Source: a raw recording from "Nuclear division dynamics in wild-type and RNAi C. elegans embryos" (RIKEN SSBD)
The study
A collection of 3D time-lapse DIC recordings of early C. elegans embryos, either wild type or with one gene silenced by RNAi, made to measure nuclear division dynamics.

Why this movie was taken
It is one recording of many, not chosen for what it shows, and may be uneventful. It films one embryo after RNAi of gars-1 (T10F2.1), a gene whose name denotes a glycyl-tRNA synthetase (general knowledge, not from the record). The listing has another gars-1 RNAi recording and several wild-type (N2) ones. Imaging is label-free DIC: no fluorescent marker, and grey levels reflect optical relief. The six panels (three across, two down) are focal planes of the same embryo, 3.5 µm apart, in reading order, so a nucleus can pass from one panel to the next. Scale 0.158 µm per pixel; no scale bar or clock is seen in the two frames supplied. There are 180 frames, 40 s apart, from 0 to 119.3 min; time since fertilisation is not recorded and anterior is not marked. Each frame was shrunk and divided by its median brightness, so overall brightness changes over time are not meaningful. 27 frames are missing and appear black. RNAi delivery and knockdown strength are not given.

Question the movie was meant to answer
When and where do nuclei divide in this gars-1 RNAi embryo, and do the timing and arrangement of divisions differ from wild type?

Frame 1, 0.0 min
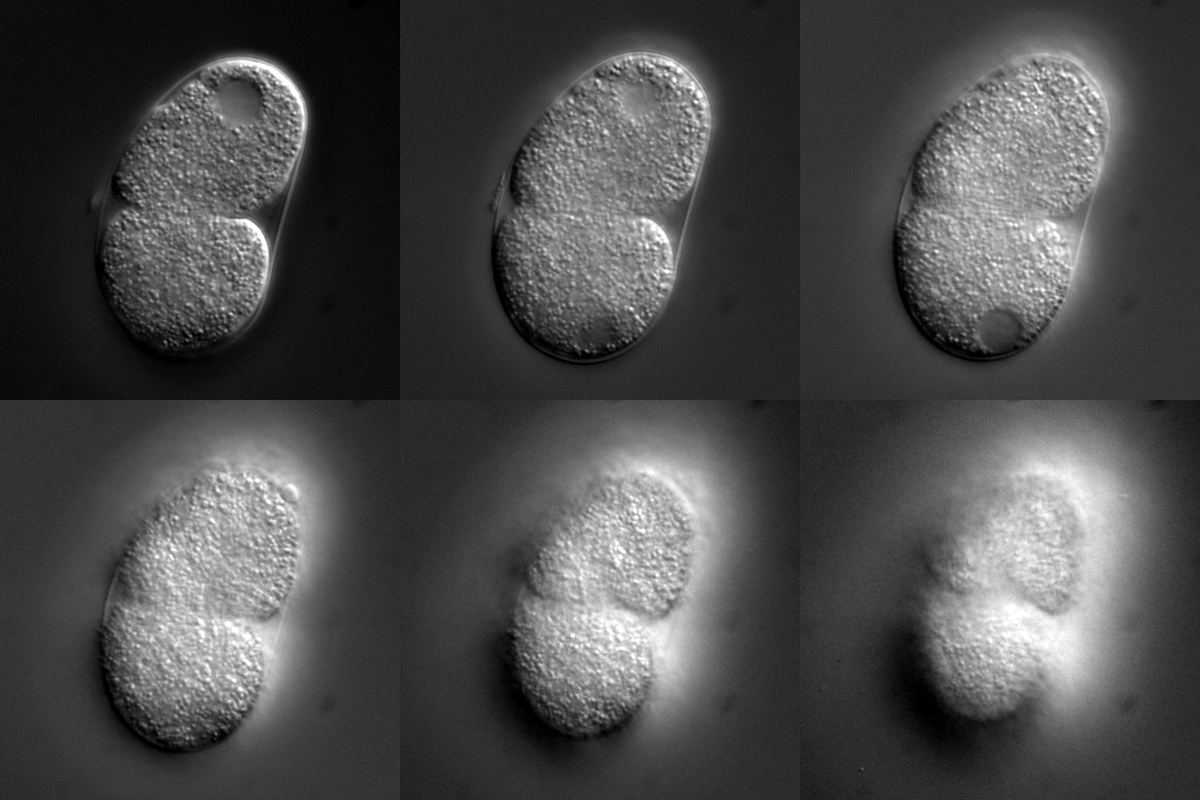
This is an early *C. elegans* embryo inside its eggshell, most likely still a single cell at pseudocleavage, before its first mitosis. Two nuclei lie near opposite poles in different focal planes, each a smooth disc that excludes the yolk granules, while a deep indentation pinches the embryo between them. I read these as the oocyte and sperm pronuclei. A small round body beside the upper end is probably a polar body, which would make that end anterior and its nucleus maternal. The lobed surface of the upper half fits the contractile anterior actomyosin cortex. A faint line joins the sides of the furrow, so a two-cell embryo is not excluded; pronuclei meeting and the furrow relaxing would settle it.

Normally, the sperm centrosomes help set polarity and their microtubules draw the pronuclei together. The first spindle then divides the zygote unequally into a larger AB and smaller P1, and AB divides before P1.

GARS-1 should charge tRNA with glycine, so its loss could limit synthesis of cyclins and other proteins, although maternal stores may buffer early divisions. The recording tests whether division timing or arrangement changes; this frame shows no clear defect.

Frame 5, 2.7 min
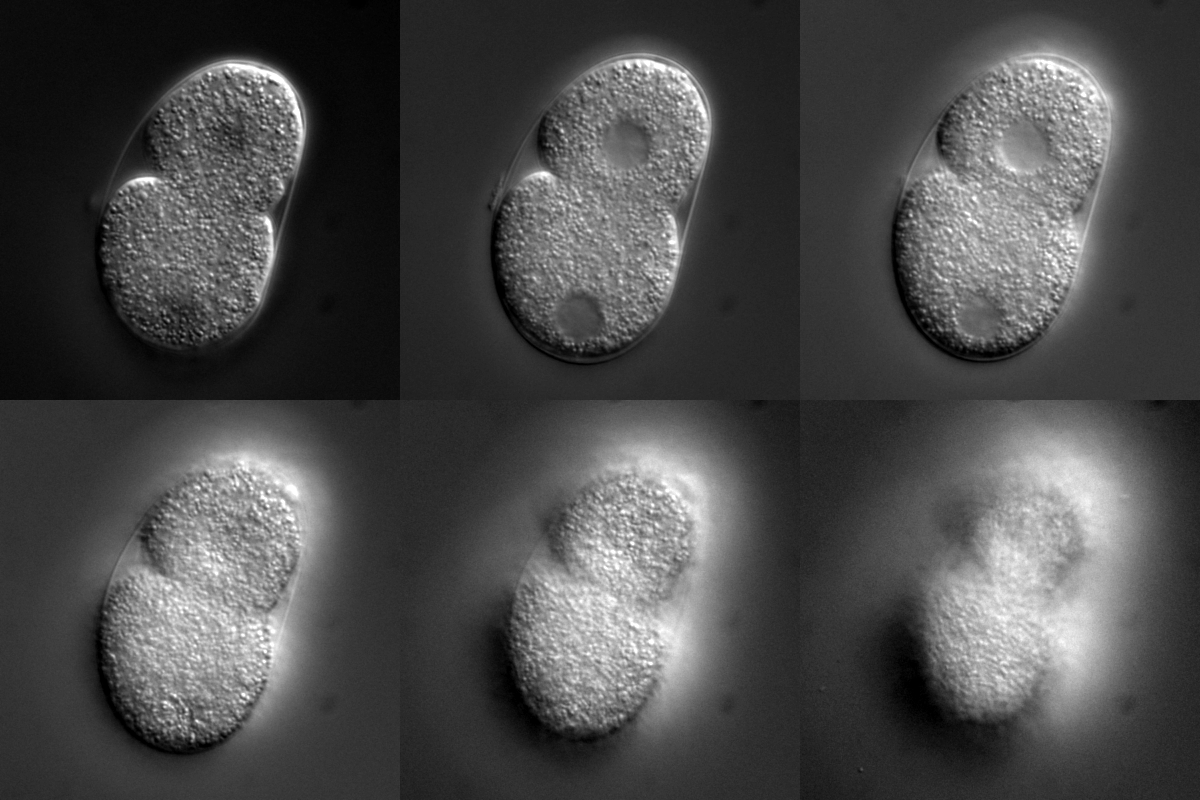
The embryo is bringing its pronuclei together while its cortex is still contracting, which supports a one-cell embryo at pseudocleavage. The putative maternal pronucleus leaves the anterior cortex and travels roughly one-seventh of the embryo's length toward the posterior, also shifting into deeper focal planes. It advances modestly at first and takes its largest step in the last 40 s. In wild type, such acceleration marks the switch from a slow phase to dynein-driven transport along microtubules from the sperm centrosomes, which is probably beginning here. The putative paternal pronucleus stays near the posterior pole, changing focal plane only slightly, and the two have not met.

The furrow is remodelled rather than completed: one side relaxes while the other deepens and shifts anteriorly, and granular cytoplasm remains continuous between the halves. The shrinking anterior half fits cortical actomyosin flowing anteriorly as polarity is established. These early steps look normal so far, although that does not show how strongly GARS-1 was depleted.

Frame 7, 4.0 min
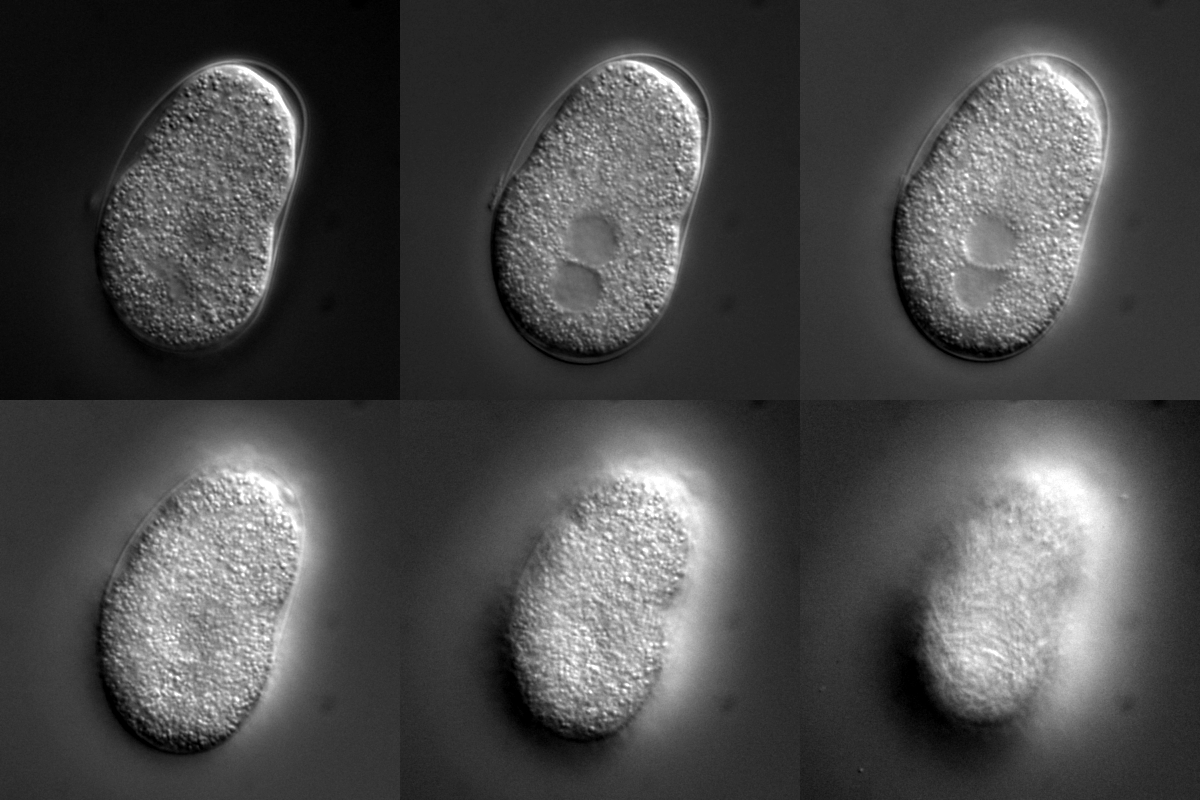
The pronuclei have met in the posterior half, and the furrow has relaxed without dividing the embryo, which settles that this is a one-cell embryo ending pseudocleavage. The maternal pronucleus covers about a tenth of the embryo's length in the first 40 s and twice that in the next, continuing the acceleration. The paternal pronucleus moves toward it steadily, by about a tenth in total, so both contribute. Probably dynein pulls the maternal pronucleus along sperm-aster microtubules while that aster moves away from the posterior cortex.

They now abut at roughly 70% of the length from the anterior, close to the usual wild-type meeting place. A distinct boundary and clear, yolk-free interiors suggest that both envelopes are still intact.

The anterior embryo rounds out and leaves a gap inside the eggshell, with only a shallow dent on one side, probably as cortical actomyosin contraction subsides. Pronuclear migration therefore gives no sign of a gars-1 RNAi defect so far.

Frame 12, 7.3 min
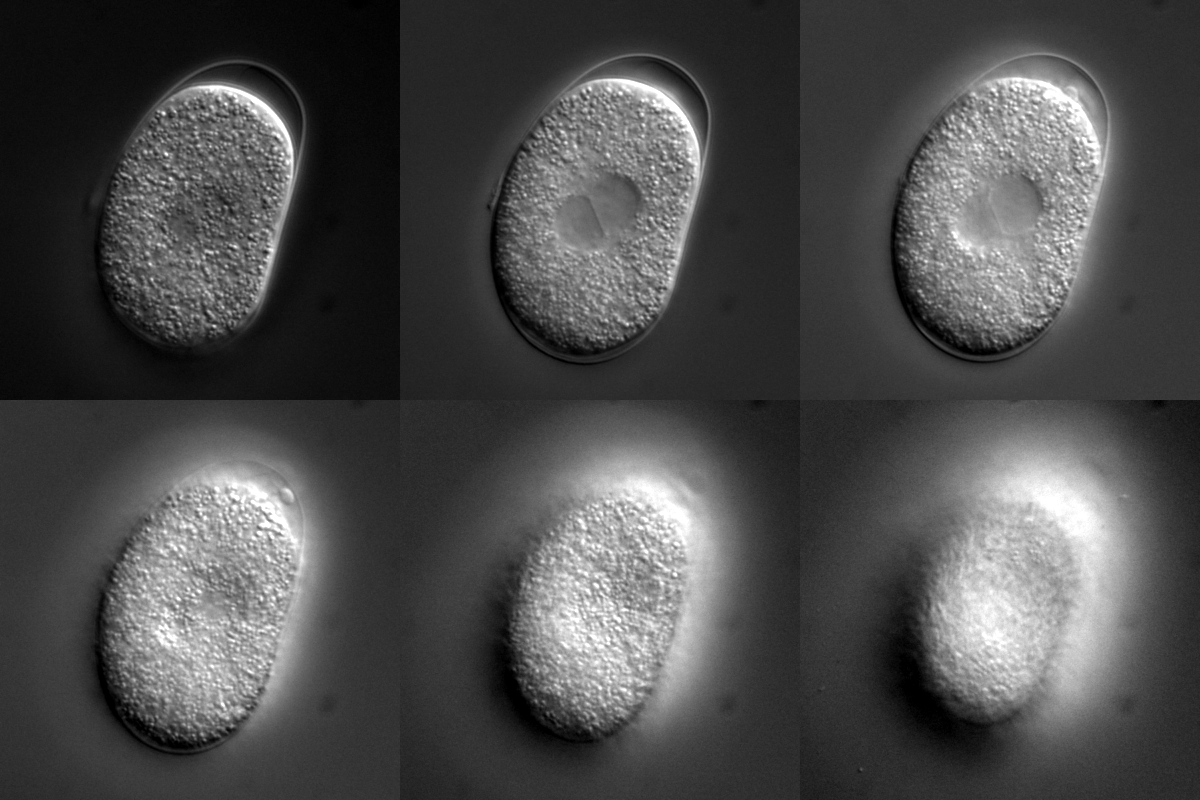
The paired pronuclei are now centring and rotating as one unit, the step that positions and orients the first spindle. Their junction moves from about 70% of embryo length to near the middle, slowly at first and fastest between 6.0 and 6.7 min. The line joining them also swings, from nearly parallel to the anterior-posterior axis to roughly 45–50° off it, turning most in the last 40 s.

In wild type, a centrosome sits at each end of the junction, and dynein pulling on astral microtubules drives both movements. The granule-poor patches at the junction's ends are probably these centrosomes, turning toward the long axis. Rotation looks incomplete.

A sharp boundary still separates two smooth pronuclei, so the envelopes have probably not broken down and no spindle is visible. The last furrow dent is gone, and the rounder embryo leaves a wider gap anteriorly, as cortical contraction probably relaxes. Nothing here departs clearly from wild type, so maternal GARS-1 or already-made proteins may suffice.

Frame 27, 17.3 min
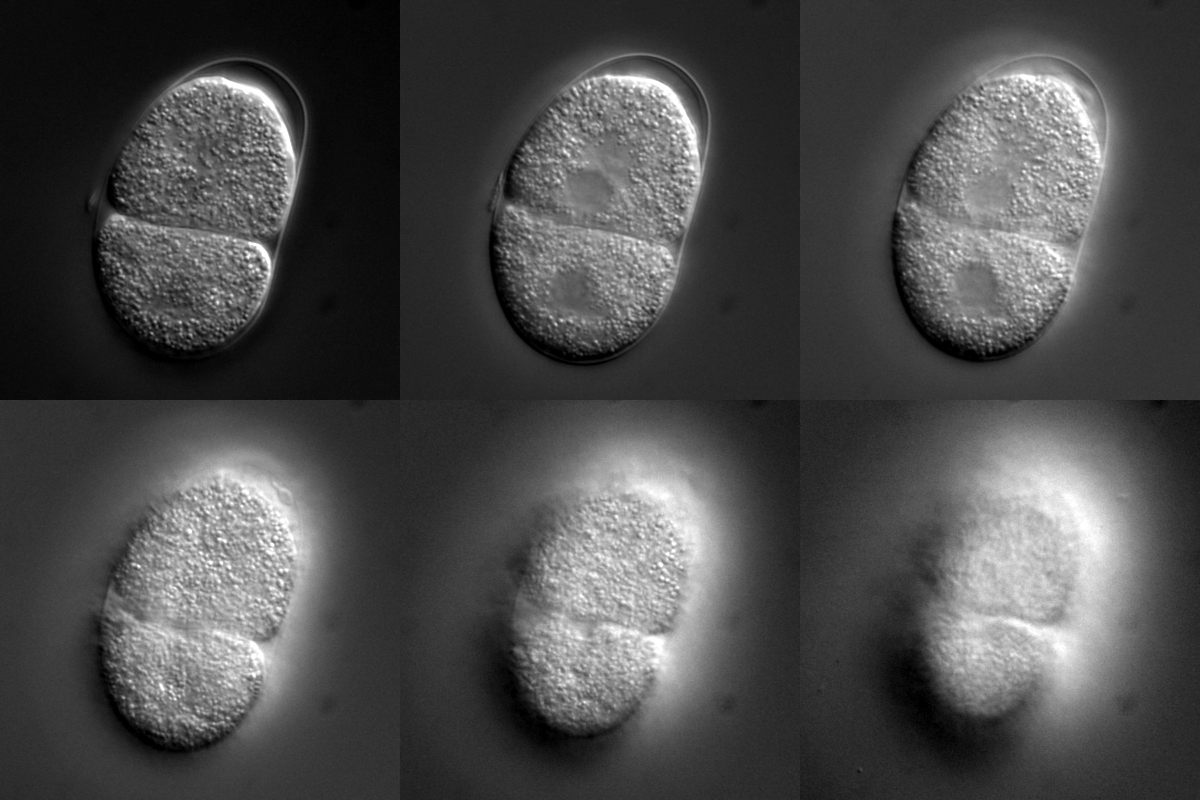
The zygote has completed its first mitosis and divided into two cells, and the daughters are rebuilding interphase nuclei. The pronuclei finish rotating before they break down: at 8.0-8.7 min the faint boundary between them lies nearly parallel to the anterior-posterior axis, so their centrosomes are probably aligned with that axis. By 9.3 min the boundary is gone and a smaller yolk-poor patch remains, so the envelopes have probably broken down.

At 12.7-13.3 min a long yolk-poor band with a broad clear zone at each end runs along the axis, fitting a late-anaphase spindle between its asters, although chromosomes are not resolved. A furrow is already cutting in from one side at 12.7 min, and a boundary crosses the embryo by 14.0 min, presumably through actomyosin ring constriction. It lies just posterior to the middle. The larger cell lies at the polar-body end, supporting that end as anterior and the cells as AB and P1. In wild type, stronger posterior cortical pulling on the spindle produces this asymmetry.

Small nuclei appear by 15.3 min and are clear discs by 17.3 min; the diffuse patch anterior to AB's nucleus is probably its centrosome region. The first division looks normal, so any GARS-1 shortage has not blocked it.

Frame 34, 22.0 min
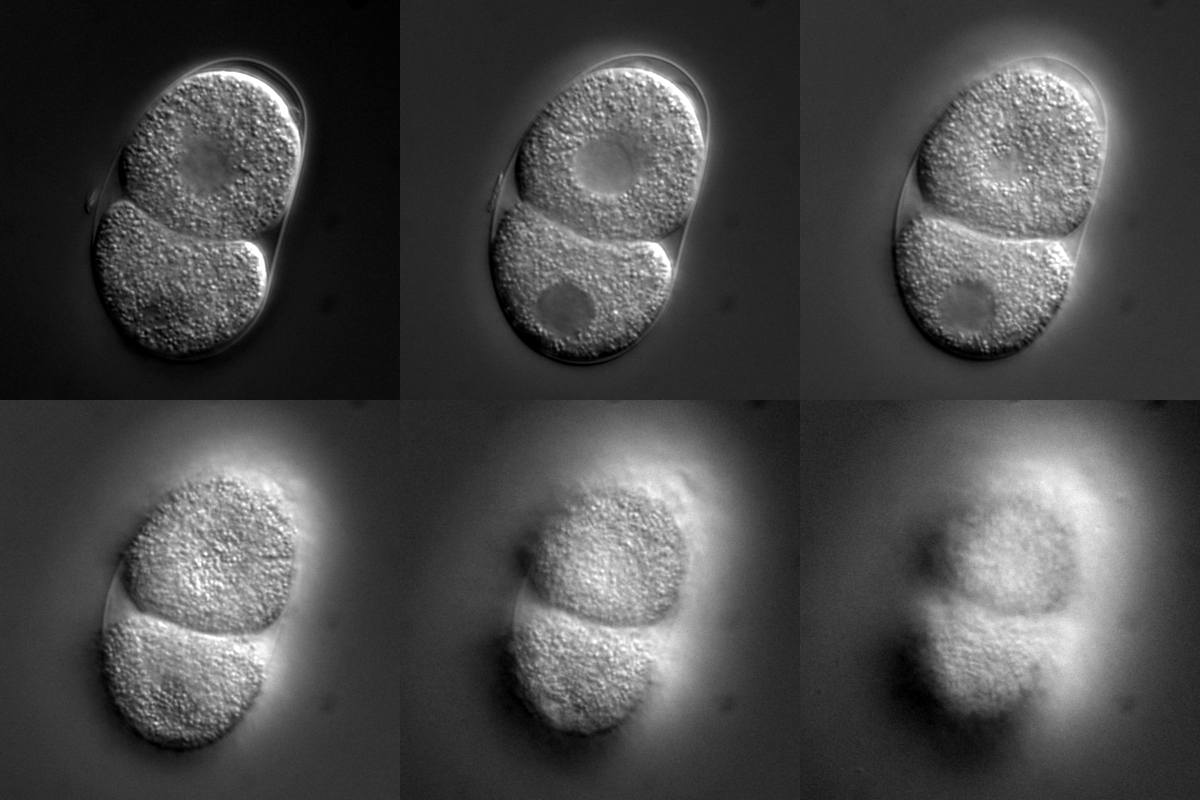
The AB and P1 cells are moving through interphase, probably into mitotic preparation, with AB apparently ahead. Both nuclei travel away from the shared cell contact, mostly by 20.0 min. AB's nucleus moves anteriorly to near its cell's centre and into a shallower focal plane, while P1's shifts posteriorly. Dynein acting on centrosomal microtubules probably drives these moves.

Both nuclei enlarge, AB's more conspicuously, to roughly 1.4 times its earlier diameter. In wild type, nuclear import and chromatin decondensation expand nuclei as DNA replicates.

AB also rounds up: its once nearly straight interface with P1 becomes strongly convex toward P1, especially after 20.0 min, and gaps open beside the contact's edges. Rising AB cortical tension is a likely cause and fits approaching mitosis. Yet both nuclei retain clear outlines, so neither cell shows nuclear envelope breakdown or a spindle. AB's apparent lead matches the wild-type order, but only the mitotic times can reveal a delay from GARS-1 loss.

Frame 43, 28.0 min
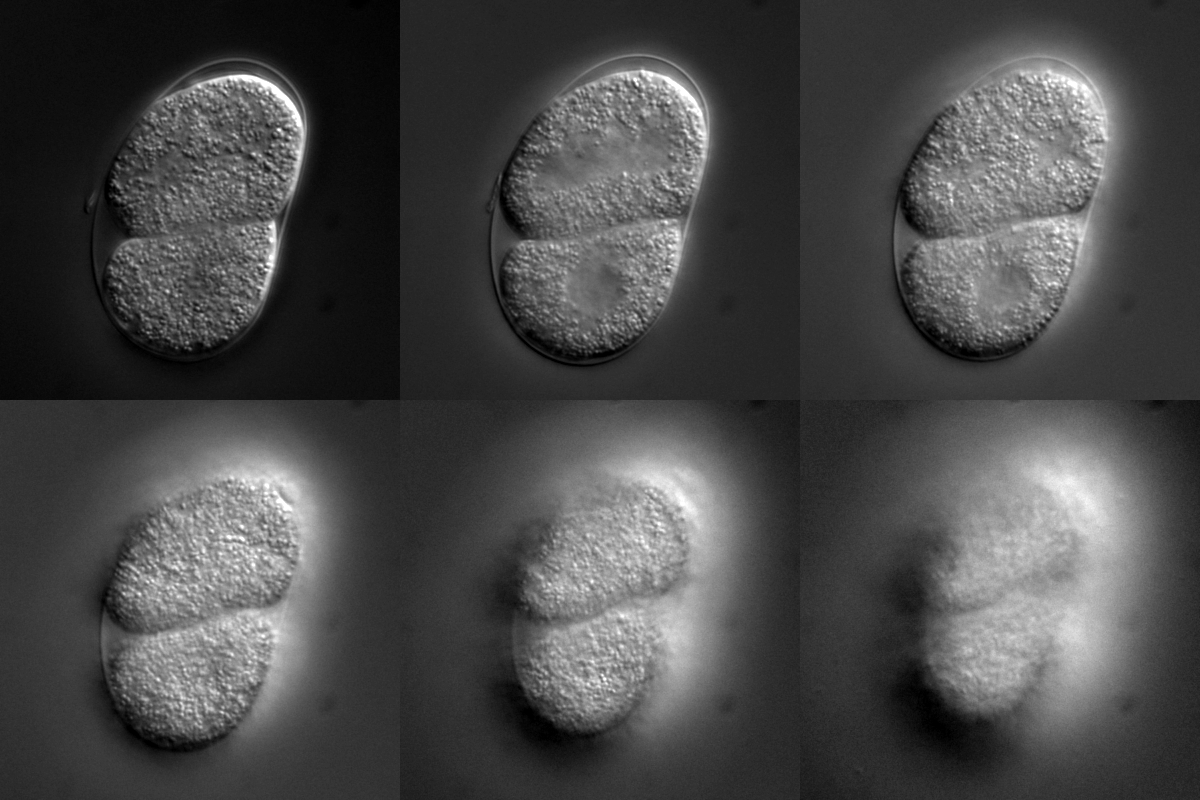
AB has entered mitosis ahead of P1, confirming the lead suggested earlier. AB's nucleus keeps a recognisable outline at 25.3 min, loses it around 26.0–26.7 min and leaves a shrinking, irregular yolk-poor zone, so its envelope has probably broken down. By 28.0 min this zone stretches across the cell, roughly perpendicular to the anterior-posterior axis, the usual AB spindle orientation. AB elongates the same way, fills much of the gap beside it in the eggshell and loses its round bulge into P1. Late spindle elongation, probably anaphase, fits this rapid change, but chromosomes are not resolved and no cleavage furrow is visible.

P1's nucleus returns from near the posterior cortex to its cell's centre, mostly between 22.7 and 25.3 min. In wild type, dynein-driven centration accompanies rotation of the centrosomes toward the long axis; the rotation is not visible here. P1's nuclear edge is still clear at 26.7 min but ragged by 28.0 min, suggesting that breakdown is near or starting. The order looks wild type, with no obvious arrest after GARS-1 RNAi.

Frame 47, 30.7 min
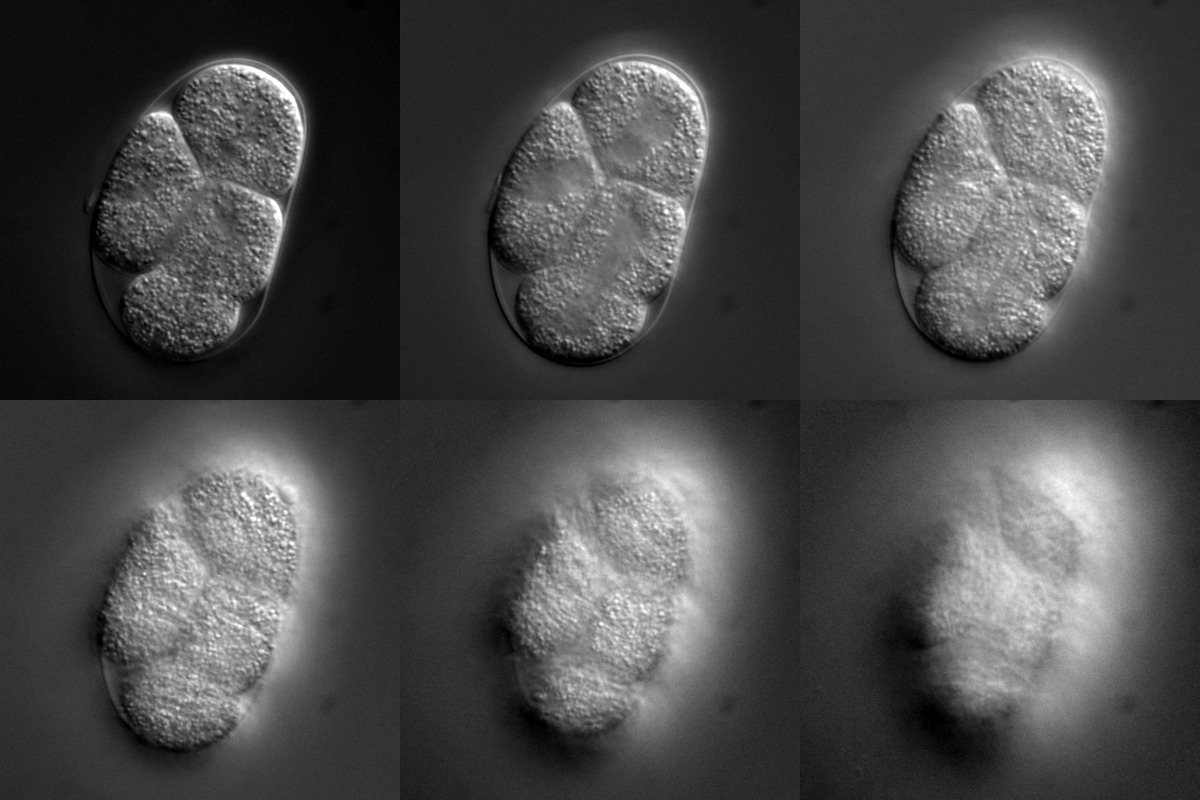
AB has divided, and P1 is starting cytokinesis about 2 min behind it, so the embryo is becoming four cells. A furrow indents AB by 28.7 min, beside a small round body that is probably a polar body; it is a deep cleft at 29.3 min and a boundary separates the daughters by 30.0 min. That confirms that the stretched AB seen at 28.0 min was in late mitosis.

As AB divides, its daughters skew along the long axis. One keeps the anterior end (ABa) while the other slides posteriorly along P1 (ABp), tilting the AB-P1 interface. In wild type AB's spindle skews by nearly 40 degrees, and chiral cortical actomyosin flows help drive this (PMC7394549); an elongating spindle squeezed by the eggshell probably contributes. ABp's side should become dorsal.

P1's nuclear outline is lost by about 28.7 min, and its yolk-poor zone lengthens roughly along the anterior-posterior axis, fitting spindle elongation. By 30.7 min a furrow cuts in nearer the posterior pole, marking out a larger EMS and a smaller P2, though separation looks incomplete. This order, lag and asymmetry resemble wild type.

